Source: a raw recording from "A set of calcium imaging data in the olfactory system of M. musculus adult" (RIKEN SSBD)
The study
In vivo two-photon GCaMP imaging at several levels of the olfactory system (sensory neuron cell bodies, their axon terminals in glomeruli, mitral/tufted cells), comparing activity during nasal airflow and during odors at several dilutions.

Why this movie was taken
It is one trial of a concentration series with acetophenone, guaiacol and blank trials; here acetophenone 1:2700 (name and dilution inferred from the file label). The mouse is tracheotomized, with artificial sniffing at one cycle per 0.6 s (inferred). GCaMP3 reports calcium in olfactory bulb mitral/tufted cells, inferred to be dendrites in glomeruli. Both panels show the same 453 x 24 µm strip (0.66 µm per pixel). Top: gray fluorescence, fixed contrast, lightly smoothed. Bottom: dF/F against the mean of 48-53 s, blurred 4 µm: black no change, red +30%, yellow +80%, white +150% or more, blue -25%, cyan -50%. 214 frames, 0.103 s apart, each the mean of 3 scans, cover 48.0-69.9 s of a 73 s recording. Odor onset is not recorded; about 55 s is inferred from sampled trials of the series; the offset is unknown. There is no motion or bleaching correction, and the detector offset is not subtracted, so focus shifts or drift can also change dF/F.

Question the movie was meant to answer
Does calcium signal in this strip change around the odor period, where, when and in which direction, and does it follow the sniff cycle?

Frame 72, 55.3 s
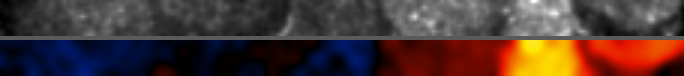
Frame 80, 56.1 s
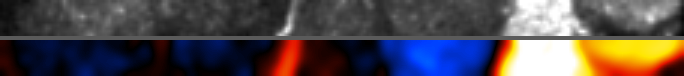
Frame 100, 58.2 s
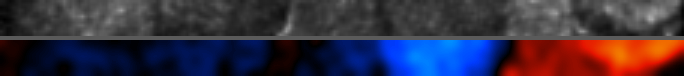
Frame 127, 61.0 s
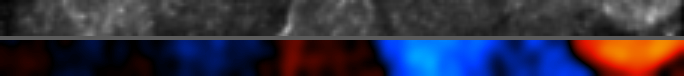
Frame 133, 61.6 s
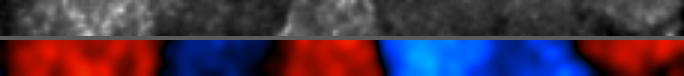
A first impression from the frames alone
Silencing recruits three adjacent glomeruli one after another, and the last one in is the first one out. Seen: the brightest glomerulus falls below its mean by 55.6 s, the small one by 58.7 s after strong excitation, and the end one from 61.9 s after weaker, sniff-locked excitation. Each then goes flat and loses its airflow rhythm. Only the last to enter, the end glomerulus, recovers its rhythm (from 66.3 s). The three glomeruli on the other side of a sharp border keep or strengthen theirs. Established: strongly driven sensory neurons can stop firing through adaptation or depolarization block, and their terminals can be inhibited presynaptically. Inference: all three may be the same response at different receptor sensitivities. The most sensitive axons would fail almost at once, the next after several sniffs and the least sensitive last, so an apparent inhibited glomerulus could be an over-driven one. The 1:300 trial, where the small and end glomeruli lose excitation sooner, fits this. The competing readings are receptor inhibition by acetophenone in the brightest glomerulus, or lateral inhibition across the block. The end glomerulus goes silent just after the probable odor offset, so its place in the series could be coincidence.

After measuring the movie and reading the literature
Over-driven smell channels may fall silent in turn
In one mouse given a strong smell, two neighbouring input stations of the olfactory bulb lost their activity and their normal response to airflow one after the other, possibly because the nose cells feeding them were driven too hard to signal, while in this trial a third went quiet only when the smell ended.

What could not be tested comes first: no weaker acetophenone trial was available, sensory axons were not imaged, and odor times are inferred. The order of events is seen; the cause is not. The trials appear to come from one mouse.

Each glomerulus collects the axons of one type of nose cell, and here all of them pulse with every artificial sniff even without odor. With acetophenone 1:2700, three neighbours fall silent at different times. The brightest drops from about 55.5 s and loses its pulse by 56 s. The small one rises to +2.8, falls through baseline at 58.7 s and is flat by 59.4 s. The end one crosses baseline at 62.0 s and its pulse returns from about 66 s. Drift, repeated frames and a display floor do not explain it; the end glomerulus shows a pulse at lower brightness. Bright-then-small holds in 2 of 2 acetophenone trials.

The wider story needs trimming. Other glomeruli change abruptly at 61.4-61.6 s, marking odor offset. At 1:2700 the end glomerulus stays excited until then, so its silence is an undershoot after the odor. At 1:300 it fades earlier and then returns, so 'last in, first out' holds in 1 of 2. The supposedly spared side contains a glomerulus whose rhythm falls from 0.097 to 0.023 during odor.

Over-drive fits the other two best. The brightest looks inhibited by acetophenone, yet in 2 of 2 trials its last peak comes early, 0.42 s after the one before, while a neighbour keeps about 0.6 s. Guaiacol 1:100 plainly excites it and then leaves it equally flat. The small glomerulus loses its excitation 0.7-0.8 s sooner at 1:300. Lateral inhibition is an unlikely sustainer, since the brightest stays silent after both neighbours have stopped.

Several measurements go against this. The early peak is hardly taller than a normal sniff, so a phase shift is possible. Deeper thresholds do not come sooner with dose. Guaiacol 1:8100 excites the brightest less than the blank does, so the blank's response may be flow rather than trace odor. Failure within the bulb is excluded only by analogy.

The phenomenon is in print. PMC11633753 shows the most sensitive glomerulus firing briefly, then dropping below baseline at high concentration, in mitral/tufted cells and sensory terminals, and explains it by depolarization block. PMC11908152 favours bulb inhibition for related responses. What may be new is loss of the airflow pulse, outlasting the odor, in two channels at different delays. The probable source paper was unreadable and may plot these trials.

Verdict: real events, an order partly set by odor offset, and a likely new case of a known kind.

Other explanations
R1. Receptor inhibition by acetophenone in bright (about 15%). For: near-immediate fall at both doses, no large excitation, early peak barely above normal. Against: early positive residual in 2 of 2; guaiacol evokes excitation then the same flat silence; cannot explain small, which is strongly excited first.

R2. Lateral or presynaptic inhibition across the block (about 10%). For: adjacency; small peaks as bright falls; mild suppression on the other side. Against: bright stays flat to 69.9 s after small (59 s) and end (62 s) stop; end stays excited and rhythmic beside silent small; guaiacol 1:100 also silences a non-adjacent glomerulus beyond the border during the odor. A contribution is not excluded.

R3. Failure at the synapse or in the bulb, such as intraglomerular inhibition, mitral/tufted block or transmitter depletion (about 10%). Only postsynaptic calcium is seen here. Against only by analogy: PMC11633753 saw the same collapse in sensory terminals. PMC11908152 attributes related non-monotonic responses to bulb inhibition, so this remains open.

R4. Artefact (<2%). Drift <=0.1 µm, opposite signs in one field, repeats in 2 of 2 trials, and rhythm visible elsewhere at equal or lower brightness.

R5. One graded series with end as third member. Against at 1:2700: end is rhythmic and excited until offset; small does likewise in guaiacol 1:100 (excited to offset, then -0.32). For at 1:300: end fades during odor, so the series may extend to it at higher dose.

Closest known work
PMC11633753 (opened passages), Sci Adv 2024: nearest.
- Same: mouse mitral/tufted glomerular calcium; the most sensitive glomerulus shifts at high concentration to a brief peak, then below baseline, with delayed rebound. Also seen in sensory terminals; attributed with a model to depolarization block.
- Differs: ethyl tiglate and hexyl acetate, one primary glomerulus per odor. Passages read do not describe loss of an airflow rhythm or neighbours failing in turn. That is all that may be left as new.

PMC11908152 (opened passages), preprint. Same: non-monotonic mitral/tufted glomeruli, strongest in the most sensitive. Differs: attributed to bulb inhibition.

PMC4585128 (opened passages). Same: reduced glomerular response traced to the periphery. Differs: 30 s odor with later test pulses. Cites Lecoq 2009 on peripheral adaptation at high concentration (PMC6666444, not readable).

PMC7335155 (opened passages): antagonism in mixtures. PMC5890244 (opened passages): raising concentration can reverse mitral/tufted excitation.

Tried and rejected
Drift, saturation, repeated frames and display floor as causes: rejected. End as third member of a series at 1:2700: rejected, offset-locked. Sharp border sparing the other side: rejected. Contiguity as a rule: not supported. Dose shortening: present for loss of excitation by 0.7-0.8 s in small, absent at deeper thresholds. Global sniff shift as cause of bright's early peak: rejected. Weaker acetophenone trial: not available. A check failed on syntax and was rerun as a check.

